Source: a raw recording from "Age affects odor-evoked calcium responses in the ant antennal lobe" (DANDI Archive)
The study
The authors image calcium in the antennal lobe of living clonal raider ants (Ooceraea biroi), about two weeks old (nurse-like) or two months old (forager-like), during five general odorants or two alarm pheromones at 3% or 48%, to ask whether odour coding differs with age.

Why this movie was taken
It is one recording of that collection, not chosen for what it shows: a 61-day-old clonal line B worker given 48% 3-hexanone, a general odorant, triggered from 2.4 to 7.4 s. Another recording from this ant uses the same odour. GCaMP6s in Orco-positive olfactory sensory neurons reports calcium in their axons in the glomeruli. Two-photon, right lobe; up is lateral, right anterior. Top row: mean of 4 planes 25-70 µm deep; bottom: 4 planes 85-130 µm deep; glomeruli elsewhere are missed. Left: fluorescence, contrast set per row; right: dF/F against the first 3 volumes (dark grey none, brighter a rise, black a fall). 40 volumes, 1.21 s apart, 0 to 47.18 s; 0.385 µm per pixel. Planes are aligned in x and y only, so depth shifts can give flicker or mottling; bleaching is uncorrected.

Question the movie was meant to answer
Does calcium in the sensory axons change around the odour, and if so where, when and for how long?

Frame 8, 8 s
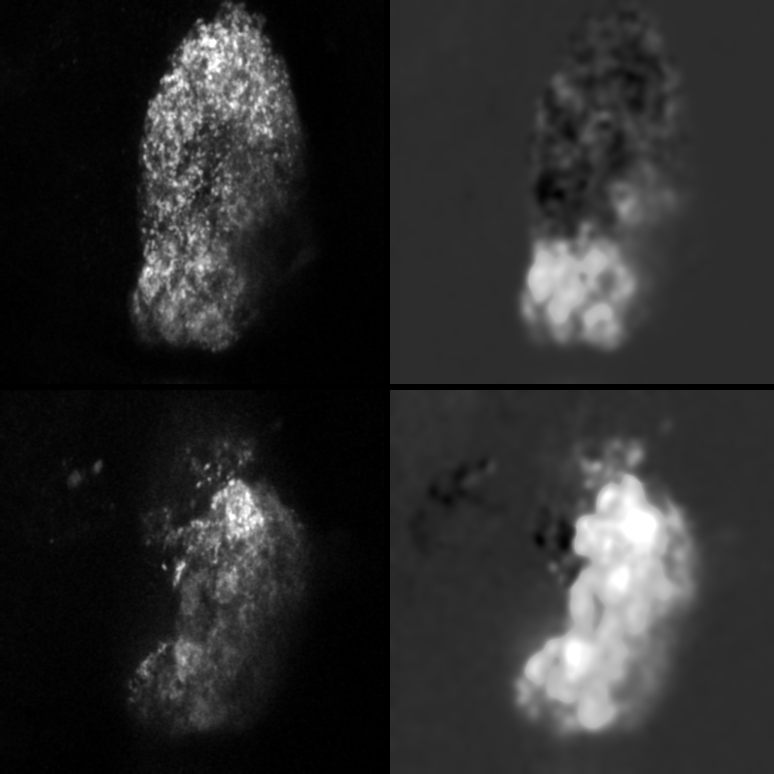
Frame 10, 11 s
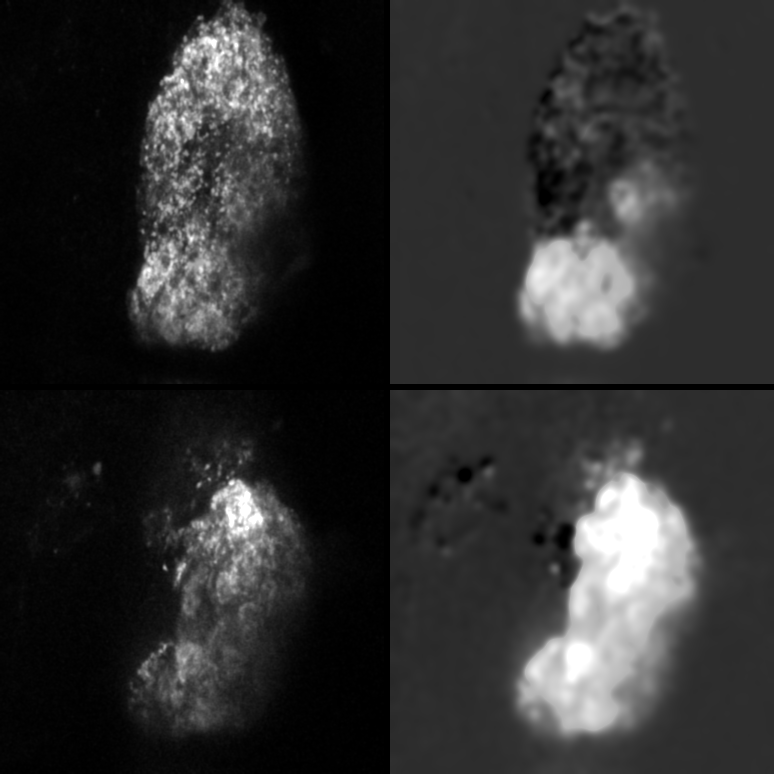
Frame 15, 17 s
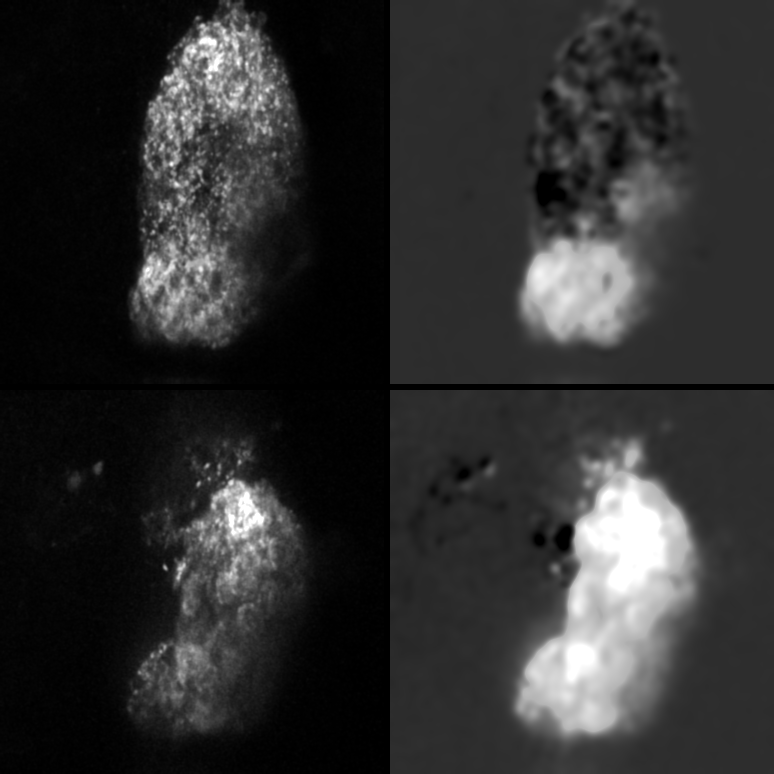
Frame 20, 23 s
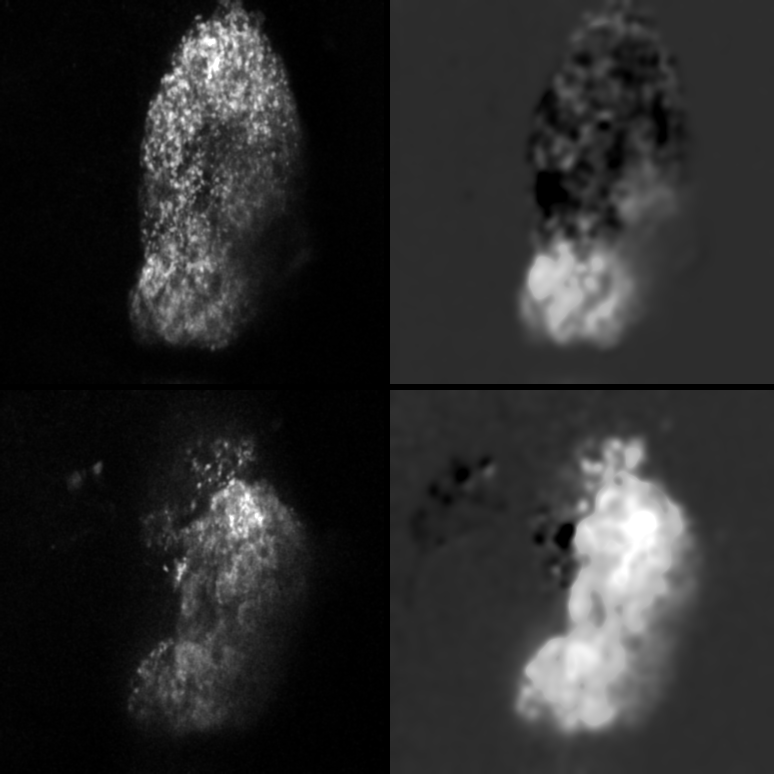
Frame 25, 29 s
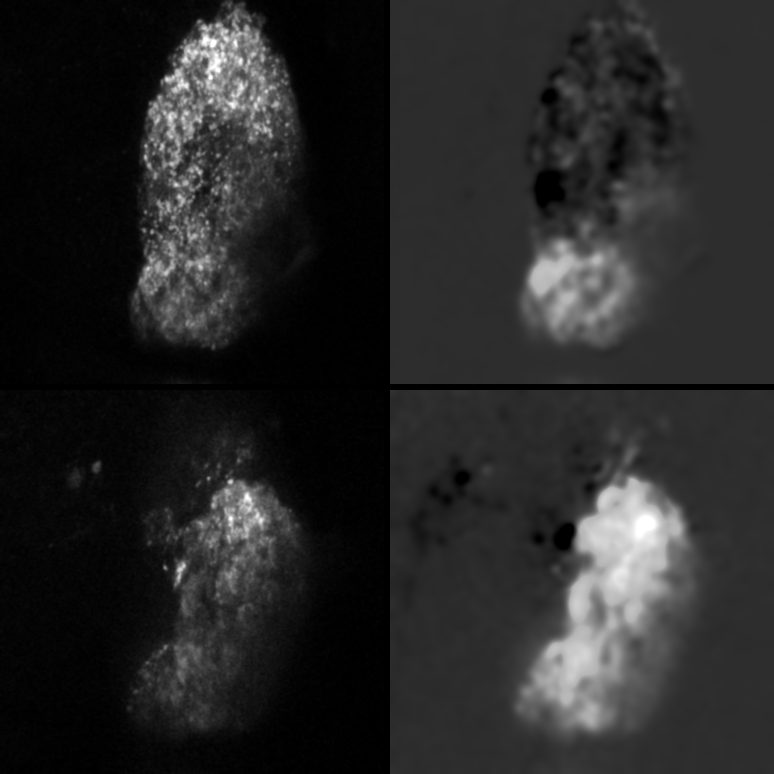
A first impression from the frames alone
Calcium climbs after the trigger ends, holds a plateau to about 16 s and settles into a raised tail that does not reach rest. Seen: the rise continues from 8 to about 12 s although the trigger ended at 7.4 s, the fall starts at about 17 s, and many deep glomeruli are still raised at 47 s. Established: GCaMP6s decay is much faster than this. Inference: calcium entry probably continues, through retained odour, slow receptor deactivation or presynaptic persistence. The levelling after about 36 s suggests a second, slower process rather than a single exponential.

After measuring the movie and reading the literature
Ant smell response outlasts a strong odour
In one recording of one old ant, smell-nerve endings stayed active for more than half a minute after a strong five-second ketone puff, which lingering odour could explain, and the flat top was missing from three other recordings of the same odour, including one from the same ant.

What is missing comes first: nobody measured odour at the antenna or spikes here, so the cause is untested. The plateau with a widespread tail is seen in 1 of 4 movies of 48% 3-hexanone.

In this old clonal raider ant, calcium in sensory terminals climbed until about 12 s, stayed within 10% of its peak to about 16 s in the strongest area and remained raised at 47 s. The pixels support that. Deep responding terminals reached dF/F 2.5 and stood near 0.6 at the end. After bleach correction 151 of 158 unclipped deep tiles kept more than 0.2, but only 64 of 91 top tiles did. Unresponsive neuropil dimmed, so bleaching hides some tail rather than creating it, and the tail map copies the response map (r = 0.85). Plane averaging could smooth a peak, yet the same averaging gives no plateau in the three comparison movies.

The timing needs correcting. Calcium first rises at 4.8-6.1 s, 2.4-3.6 s after the marked trigger, and comparison movies peak at 9.7-10.9 s. Methods describe a 3 s delay and 5 s of odour. Much of the climb after the trigger is thus probably odour still arriving.

A slow fall occurs in all four movies. The flat top does not: the others stand at 0.65-0.68 of peak at 15.7 s. The tail differs by degree, since bleach correction leaves about 0.2 of peak elsewhere. This trial recruited 167 deep tiles against 21 in the same ant's other recording. Yet size is not the whole story: deep tiles of matched amplitude hold 0.93 of peak at 14.5-16.9 s here against 0.67 and 0.72 in two other movies. Something trial-wide was prolonged. A larger, longer-lingering odour dose is the simplest inference; a change in the ant or slow terminal calcium clearance remains possible.

The second slow process is weakly supported. A constant improves the mean fit by about 8-10 BIC units, but deep residuals are autocorrelated, about one tile in five demands it, and one exponential predicts 0.43 of the observed 0.56. Late tissue drift may contribute.

The paper reports that 3-hexanone responses in PGb decline more slowly in old ants (Figures 4, S4C, S4D) and sums responses through frame 40; the passages read discuss no lobe-wide tail. Prolonged post-odour calcium in fly sensory axons is known. This is a real but largely ordinary long response in one trial. A PID trace at the antenna, several minutes of recording and a dose series would separate lingering odour from lingering calcium.

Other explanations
1. Neural or terminal calcium persistence (continued firing, slow receptor deactivation, presynaptic calcium handling), about 27%. For: fall with tau 12-18 s is slower than GCaMP6s alone (established knowledge); fly ORN terminals keep calcium sustained while firing adapts, though during odour. Against: 0 of 3 other movies has the plateau. A trial-wide state would also explain the amplitude-matched result, so it is not separated from lingering odour.
2. Indicator saturation, about 5% as main cause. For: local dF/F reaches 5. Against: 46 deep tiles with peak 0.6-1.8 plateau as well; it cannot make the tail.
3. Depth drift, bleaching, display scaling or averaging, about 8% for the tail as a whole; drift may add to the late levelling. Averaging four planes and several glomeruli per tile can blend time courses and smooth a peak, but the same averaging in the three comparison movies gives no plateau.
4. A separate second slow process in the decay: weakly supported; not claimed.

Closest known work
Nearest, opened: PMC11265976, same data; reports a slower 3-hexanone decline in old PGb. Left as new: only that one old-ant trial shows a lobe-wide plateau and tail.
PMC5960692 (opened, passages): Drosophila ORN axon calcium, 10-s odours, classed on, off or prolonged, with bleach correction and PID-checked pulses; same in showing post-odour calcium in sensory axons; differs in that post-odour patterns were dissimilar to odour patterns, whereas here the tail map copies the peak map (0.85), and its odours were far more dilute.
PMC6581506 (opened, passages): Drosophila ORN terminals keep sustained calcium while odour continues despite adapting firing; I found no terminal tail after offset in the passages read.
PMC11449909 (abstract only): moth and Drosophila ORNs, stimulus-duration coding with sharp pulses.
An earlier method paper tried as PMC10334690 from memory was not in the open collection.

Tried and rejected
Clipping as the source of the plateau (rejected). Bleaching or neuropil shift as the source of the tail (wrong sign). Amplitude alone as the source of the plateau: rejected by amplitude-matched deep tiles; correlations of peak with time of peak (rho -0.09, not significant), half-decay (0.22) and tail/peak (0.19) are weak. Optical spread as the whole cause: not supported, 11 distant weak tiles keep the plateau. Motion regressor from bright upper puncta does not remove the constant (deep BIC -131.6 with, -131.9 without), though this crude regressor also contains signal. The two-exponential fit was unidentifiable (second tau ran to its 3000-s bound). Trial order of the two same-ant recordings could not be established. The unresponsive deep mask in the main movie is small (753 px) and was not relied on. Against my reading: one strong deep tile in rec_16037035 peaks at 20.6 s and keeps 0.84 of peak at 14.5-16.9 s with a tail of 0.73, so long responses occur there locally; 3 weak top tiles in rec_16048651 reach 0.91.

